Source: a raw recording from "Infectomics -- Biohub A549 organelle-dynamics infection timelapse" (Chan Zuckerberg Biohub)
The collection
Live human A549 lung adenocarcinoma cells with fluorescent reporters were filmed by light-sheet and label-free microscopy to follow organelle dynamics with and without flavivirus infection. With this marker there are 30 fields of Zika virus infection (MOI 5) and 6 uninfected fields, all in well D6.

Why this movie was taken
It is one uninfected control field (no virus or vehicle), not chosen for what it shows. Left: fluorescence; green = G3BP1 (cytosolic; gathers in stress granules), magenta = pAL17 (viral infection reporter). From general knowledge, not the record, such sensors are anchored in the endoplasmic reticulum and move into the nucleus once cut by the viral protease. Right: label-free phase of the same field, one plane. 55 frames, 30 min apart, from 3 to 30 h after the other wells were infected (taking the archive's time as the first frame). 0.227 µm per pixel. Fluorescence is a projection that may miss part of the cells' depth, with gamma 0.7 and fixed contrast; the brightest parts can saturate. Bleaching, drift and focus are uncorrected. Fields of this well may overlap.

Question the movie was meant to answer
Without virus, how do the distribution and brightness of G3BP1 and pAL17, and the cells' shape, number and movement, behave over this period?

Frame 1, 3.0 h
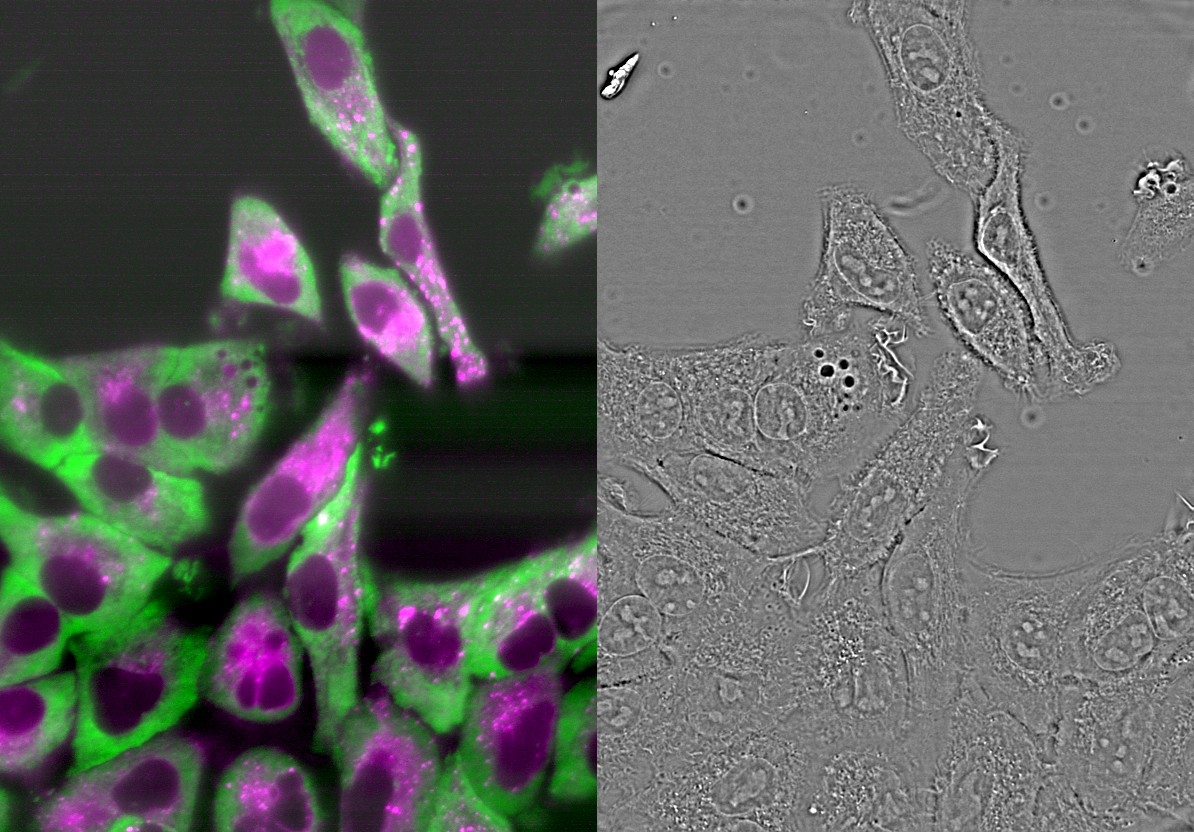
These A549 lung carcinoma cells are uninfected, so they set the baseline for two reporters. G3BP1 is an RNA-binding protein that normally stays dissolved in the cytosol. In other work, when stress stalls translation, it condenses with untranslated mRNA into stress granules, a response Zika virus can suppress (PMC6613768). pAL17 is probably tethered to the ER until viral protease cuts it and frees it to enter the nucleus, as in a similar published reporter (PMC9640912). Here, any granules or nuclear shift must come from the cells, the culture or the imaging.

The cells look unstressed by this measure: G3BP1 is spread through the cytoplasm and excluded from nuclei, without the clear scattered granules of a stress response, though its level differs widely between neighbours. pAL17 is concentrated beside nuclei, consistent with ER-rich cytoplasm, and in many puncta, most densely in one slender cell. Those puncta may be lysosomes or reporter aggregates. Nuclei carry only a weak pAL17 signal, part of which could be out-of-focus cytoplasm in the projection, so this faint level is the reference for uncut sensor.

The cells form a spread sheet bordering open substrate, where a few elongated cells lie with room to migrate. Phase shows intact nuclei with nucleoli, but two cells deep in the sheet already have nuclei split into several lobes, one with small separate bodies beside it. Such shapes therefore predate the filming. One edge cell holds round vacuoles or droplets that exclude G3BP1.

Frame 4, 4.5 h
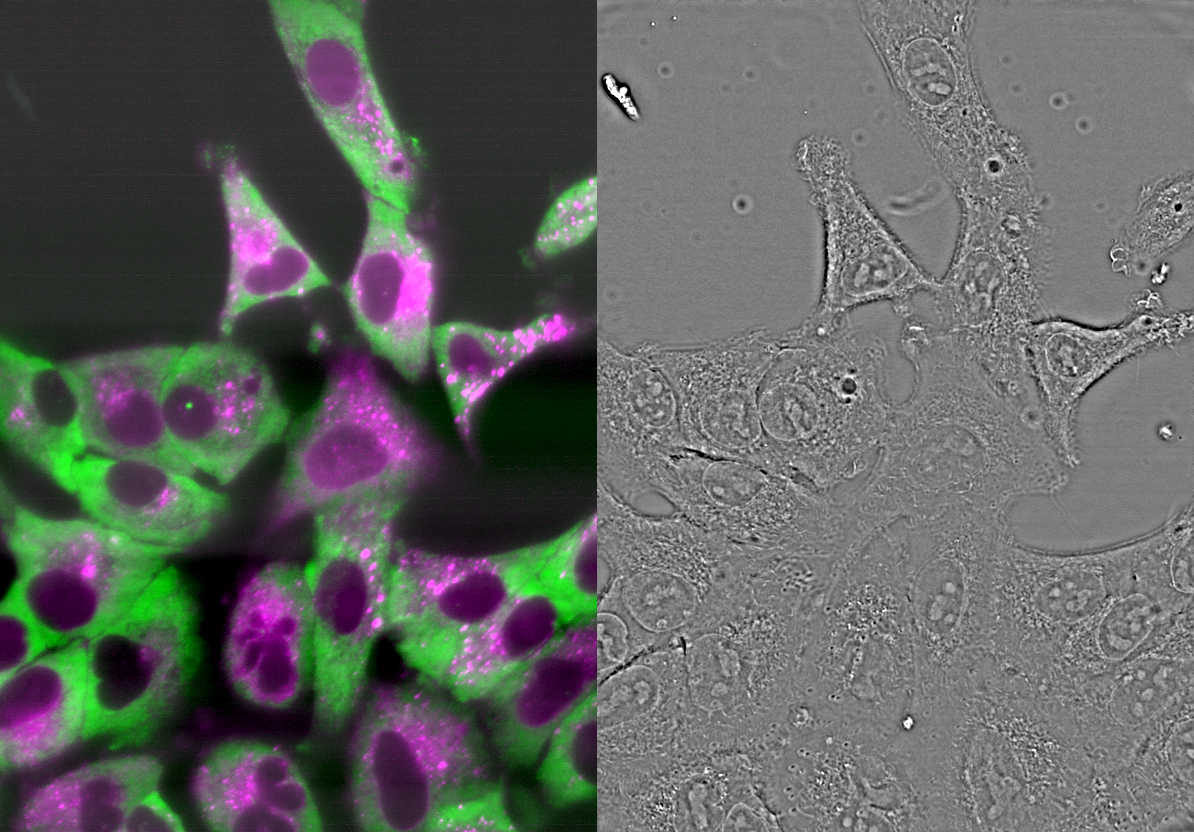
The cells at the sheet's margin are crawling and exchanging contacts, as expected of healthy A549 cells with open substrate. The pAL17-rich spindle cell advances into the gap and flattens into a fan, probably by Arp2/3-driven lamellipodial spreading; its pAL17 looks dimmer and more resolved into puncta, perhaps simply because it is thinner. The slender punctate cell lets go of its upper neighbour and shortens into a branched shape, carrying its puncta into its new arms. Cells packed in the sheet move less.

In the vacuolated edge cell, several vacuoles reduce to one over 1.5 h. Short-lived ruffles at this and other cell edges make macropinosomes that fuse or shrink a plausible explanation, though droplets are not excluded.

G3BP1 remains diffuse, except for one compact spot over that same cell's nucleus. It is already faintly present at 3.0 h and brightens at each step to 4.5 h, so it grows over at least 1.5 h. A single spot is not a stress-granule response, and the projection cannot show whether it is intranuclear. Nuclear pAL17 stays weak, as expected without viral protease.

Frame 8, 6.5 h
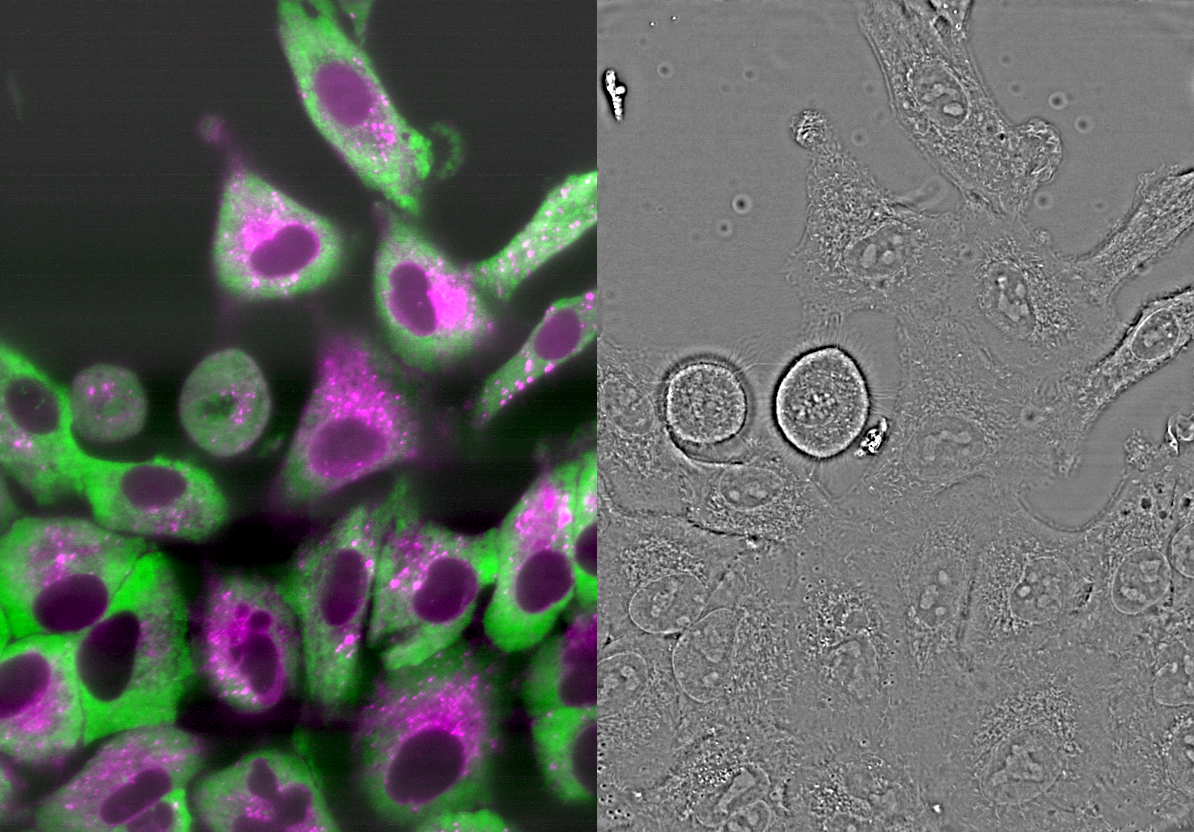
Two neighbouring cells at the sheet's edge are probably entering mitosis about half an hour apart. The first has lost its nuclear outline and pulled in its margins by 6.0 h, while its partner, the formerly vacuolated cell, is contracting with its nucleus still intact. By 6.5 h both are smooth spheres, as expected when cortical actomyosin tension and osmotic pressure round a dividing cell. In the partner, G3BP1 now fills most of the former nuclear area except an irregular central patch, probably condensed chromosomes after nuclear envelope breakdown. Their G3BP1 looks dimmer, perhaps because tall cells exceed the imaged depth. Neither blebs, which argues against apoptosis, but only division would settle it.

The partner's G3BP1 spot fades from 5.0 h and is gone by 6.0 h, before its nucleus disappears, so it was transient. Elsewhere, the uppermost cell gains and loses vacuoles beside a ruffling edge, strengthening the macropinosome explanation. The slender cell retracts its trailing arm. No stress granules or pAL17 nuclear shift appear.

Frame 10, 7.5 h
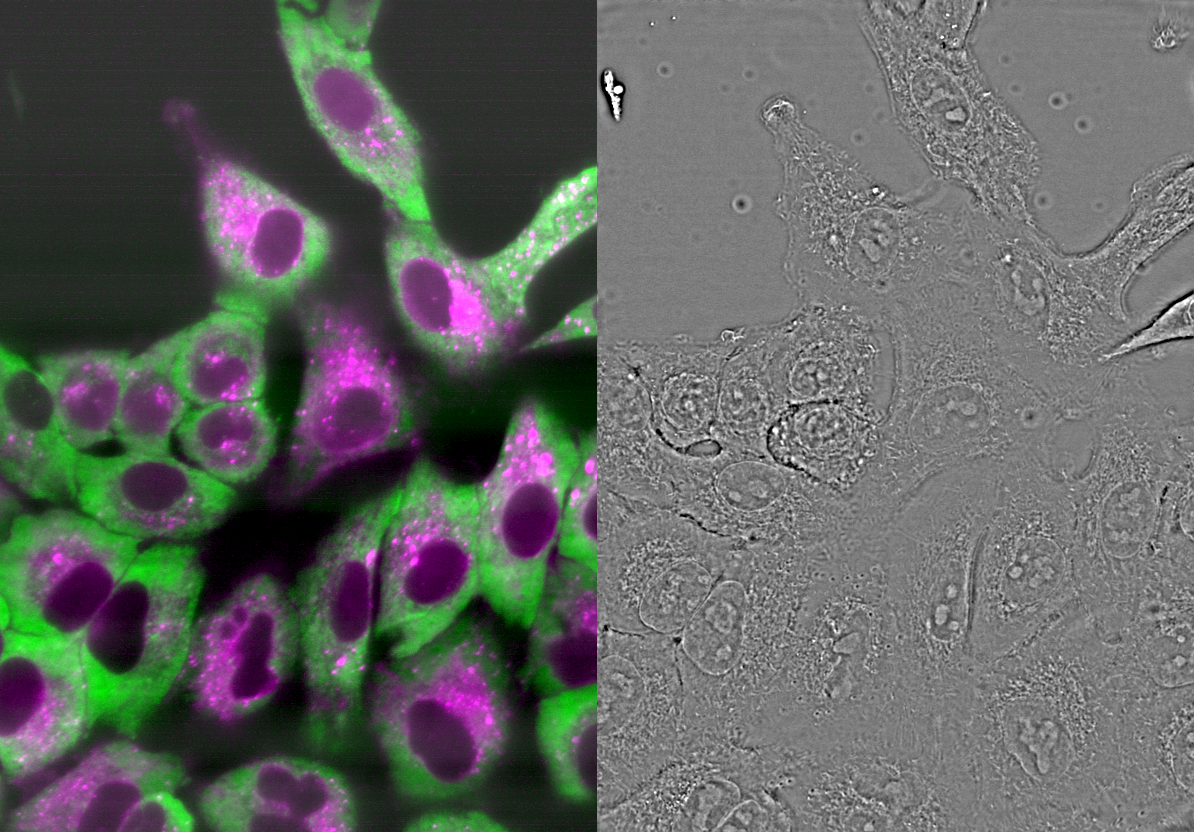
Both rounded cells were indeed in mitosis: each has split into two daughters by 7.0 h, so division took less than half an hour after the last spherical view, and the apoptosis alternative is gone. At 7.0 h the daughters are still plump with knobbly margins, as is common when the cortex relaxes after cytokinesis. The partner's daughters have small, poorly cleared nuclei, while the first cell's are larger, which fits its earlier mitotic entry. By 7.5 h all four are spreading and rejoining neighbours, and the nuclei of the partner's daughters have enlarged and exclude G3BP1 again, implying resealed envelopes and resumed nuclear import.

Their cytoplasmic G3BP1 brightens as they flatten, supporting a height effect rather than protein loss. pAL17 puncta are shared between daughters and cluster at their nuclei. Nuclear pAL17 looks slightly higher than in flat neighbours, probably overlying cytoplasm, a useful caution for reading infected wells.

The slender cell pulls its tail away and largely leaves the field. No stress granules form.

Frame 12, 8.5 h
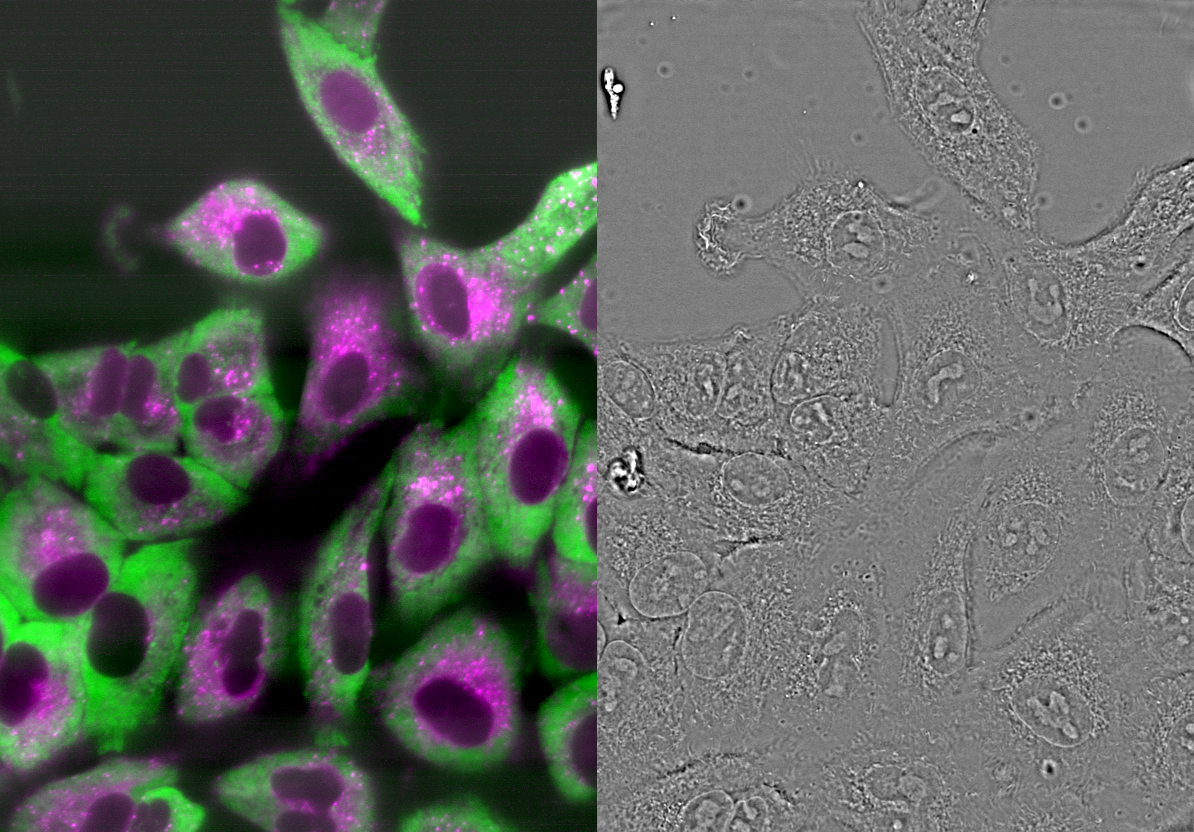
The daughters continue to leave mitosis, flattening back into the sheet. In the pair nearest the gap, pAL17 puncta move off the nuclei and gather beside them by 8.5 h, probably as microtubules regroup organelles around each centrosome. The nuclei darken as this happens, consistent with their earlier signal being overlying cytoplasm rather than cut sensor. That support is weak, because pAL17 drops by about a tenth over the whole field between 8.0 and 8.5 h, and other fields show the same step, so part of the darkening is imaging. In the other pair the two nuclei have drawn close together. The daughters may simply be pressed together, but without a clear boundary between them, furrow regression into one binucleate cell is also possible.

The isolated triangular cell in the upper gap, a different cell from the one that flattened into a fan, changes direction. Its single ruffling arm gives way to competing protrusions at 8.0 h, then to one arm turned to the side with a crescent ruffle, leaving fine, probable retraction fibres behind. This resembles Rac-driven front selection. A punctate cell, perhaps the slender one returning, spreads in at the field's edge.

G3BP1 stays diffuse, so neither division nor migration has triggered stress granules.

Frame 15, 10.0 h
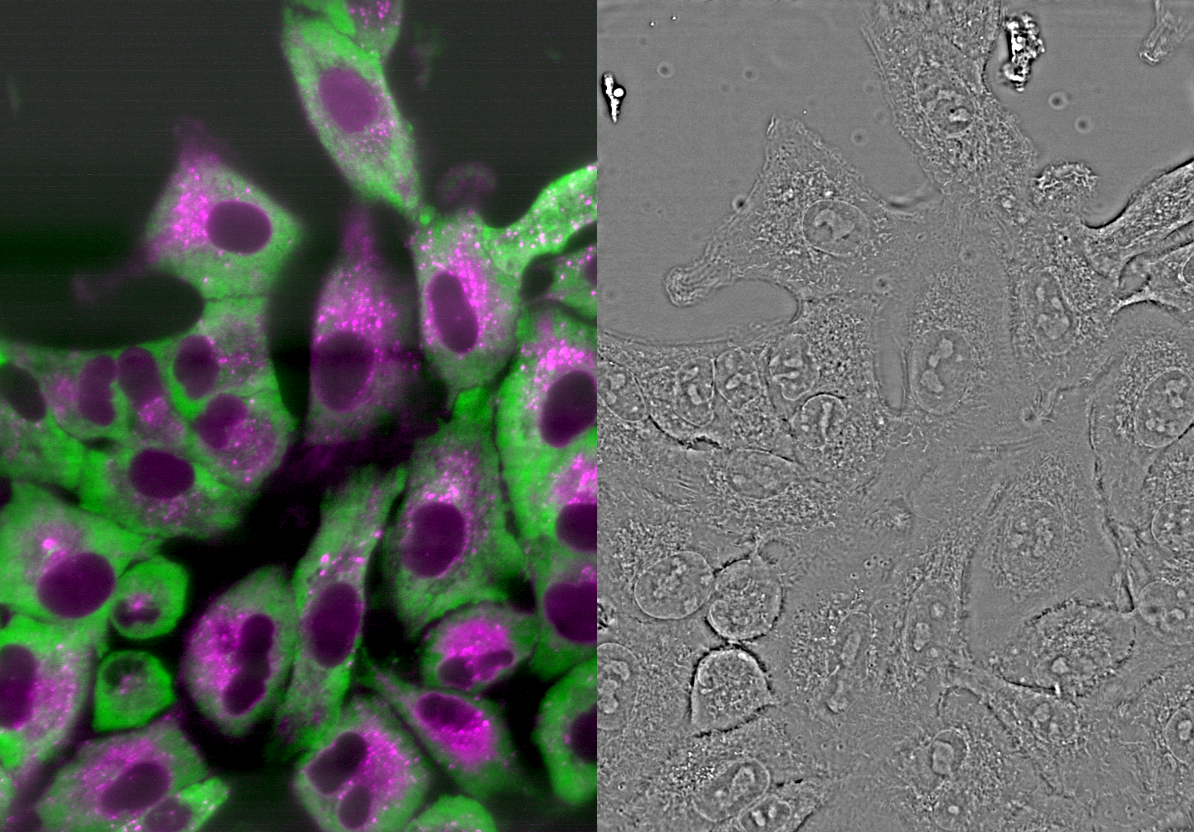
Two more cells divide, showing how quickly this uninfected population can pass through mitosis. The large flat cell still has an intact nucleus at 9.0 h, is already cleaving at 9.5 h, and is two spreading daughters by 10.0 h. Its knobbly margin during cleavage probably reflects cortical blebbing that releases pressure as the actomyosin ring contracts. Both daughters exclude G3BP1 from their nuclei again, though one nucleus is strongly lobed, either normal reassembly or imperfect segregation. The G3BP1-rich cell follows: G3BP1 fills its former nuclear area at 9.5 h, and by 10.0 h it is two rounded daughters with small, poorly cleared nuclei.

In the earlier close-nuclei pair, cytoplasm now separates the nuclei, weakening the furrow-regression explanation.

The triangular cell swaps its old arm for new protrusions and joins the sheet across a shared concave margin, consistent with tensioned actin. G3BP1 forms no stress granules, and pAL17 remains weak in nuclei despite repeated envelope breakdown.

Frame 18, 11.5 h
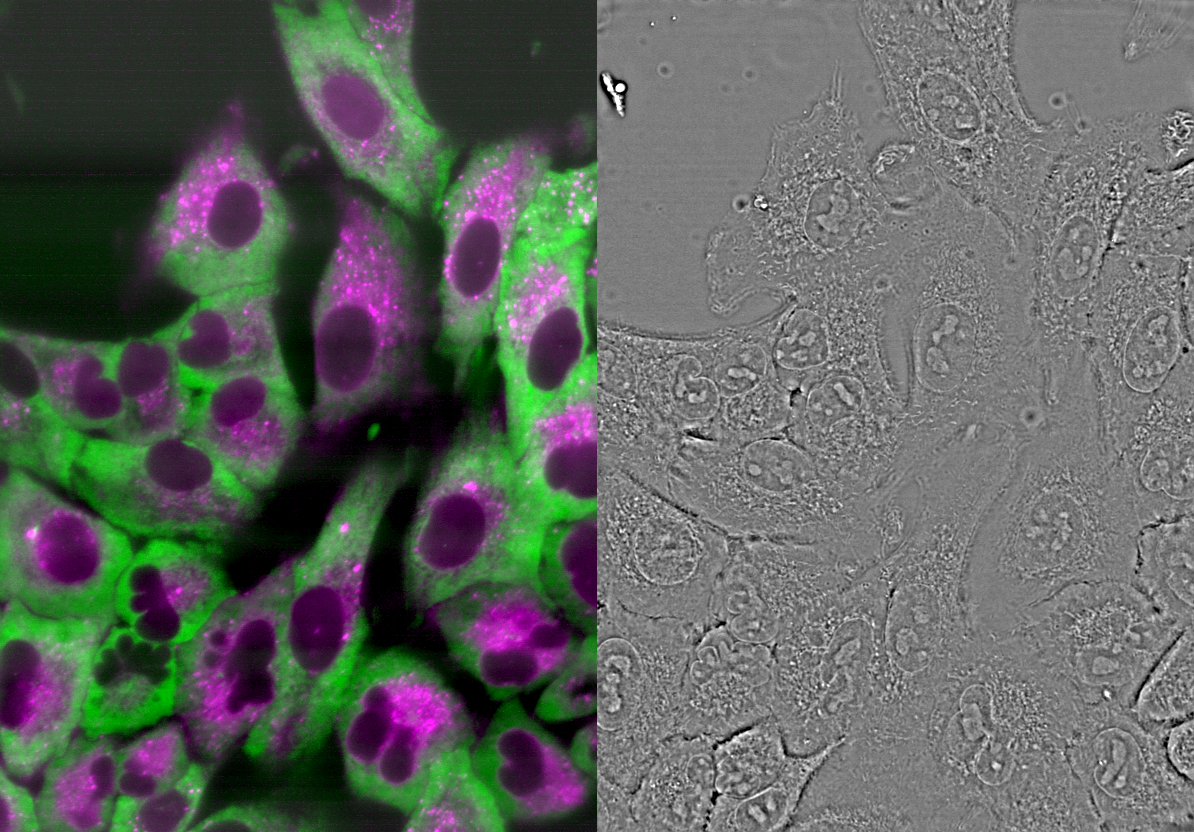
The newest daughters are rebuilding misshapen nuclei, suggesting that some chromosomes did not gather into one compact mass before envelopes re-formed. The G3BP1-rich pair flattens, and its nuclei clear G3BP1 but open into several lobes, one a petal-like rosette by 11.0 h. The lobes exclude G3BP1, so import is probably working. In one daughter of the large flat cell, a smaller body now sits apart from the main nucleus, shifting the earlier choice toward imperfect segregation, although a narrow bridge could be hidden. Aneuploid cancer lines often missegregate, and normal early-G1 nuclei can be lobed. Imaging stress is possible, but a neighbouring cell's lobes and small bodies have been present since the first frame, so filming is not needed to produce them.

Two more cells divide. One at the sheet's lower edge contracts at 10.5 h, blebs violently at 11.0 h and becomes two spreading daughters by 11.5 h, so that blebbing was mitotic rather than apoptotic. Another at the right edge has lost its nuclear outline by 11.0 h and is two cells by 11.5 h.

A pAL17-rich cell beside the gap pulls in its rear, advances a narrow arm, then broadens, while the triangular cell's side arm collapses into a wide margin. Stress granules and a pAL17 nuclear shift remain absent.

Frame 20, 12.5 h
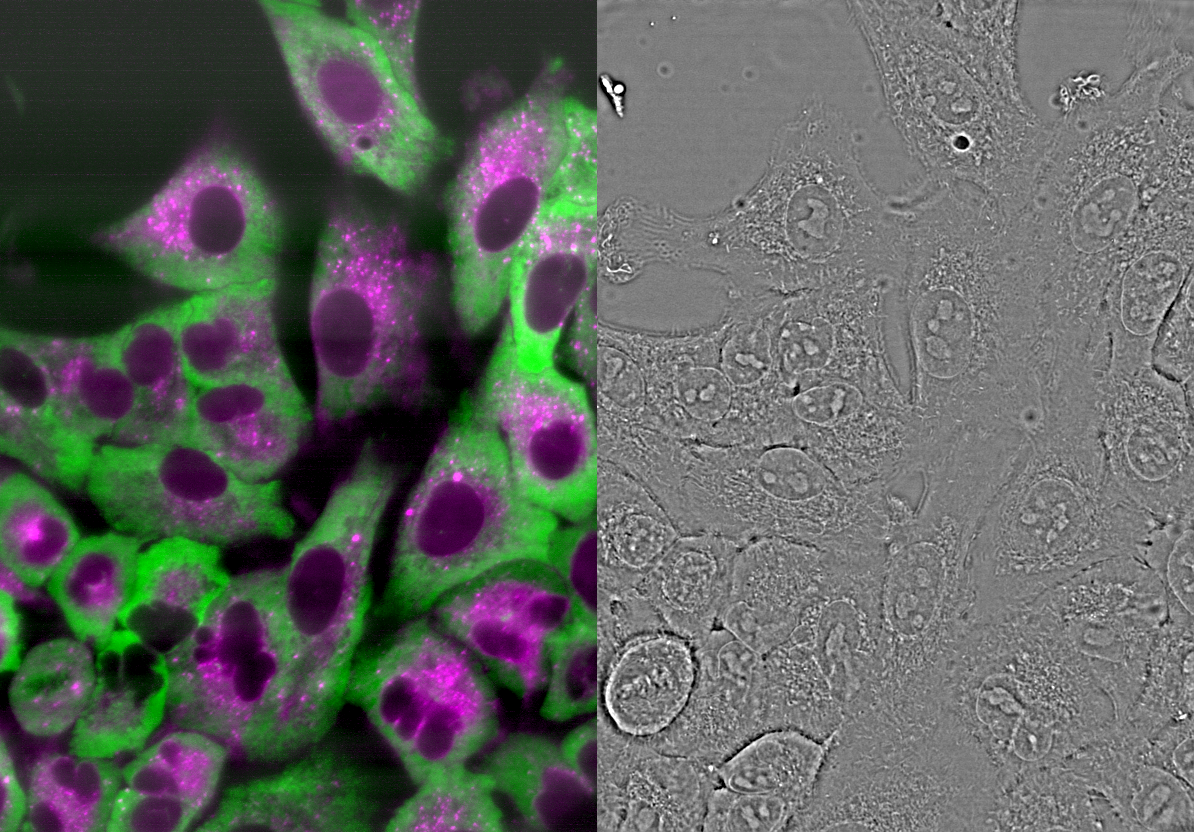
Another cell at the left of the sheet completes mitosis within an hour, so its spindle checkpoint was not held up for long. Its nucleus is intact at 11.5 h. By 12.0 h G3BP1 has flooded the nuclear area except for a central bar, which phase shows as an aligned chromosome plate, and by 12.5 h two small daughters have nuclei clearing G3BP1. Its neighbour is now a sphere with chromosomes visible and its nuclear boundary lost.

In the G3BP1-rich pair, the rosette shows fewer, larger lobes at 12.5 h, but its outline differs in every frame, so rotation or squeezing explains this as well as consolidation. Elsewhere, deeply lobed nuclei and the small separate bodies persist. Missegregation remains likely for newly divided cells, whereas the central cell's lobes and bodies date from before filming.

The uppermost cell gains a round, G3BP1-excluding vacuole, its core about 2.6 µm across at 12.0 h and 3.0 µm by 12.5 h. The edge at that end was ruffling beforehand, so a macropinosome enlarging by fusion is plausible. The triangular cell pulls in its wide margin, then pushes out a ruffle-tipped side arm. The pAL17-rich cell beside the gap advances behind an arm of its own. Stress granules and a pAL17 nuclear shift remain absent.

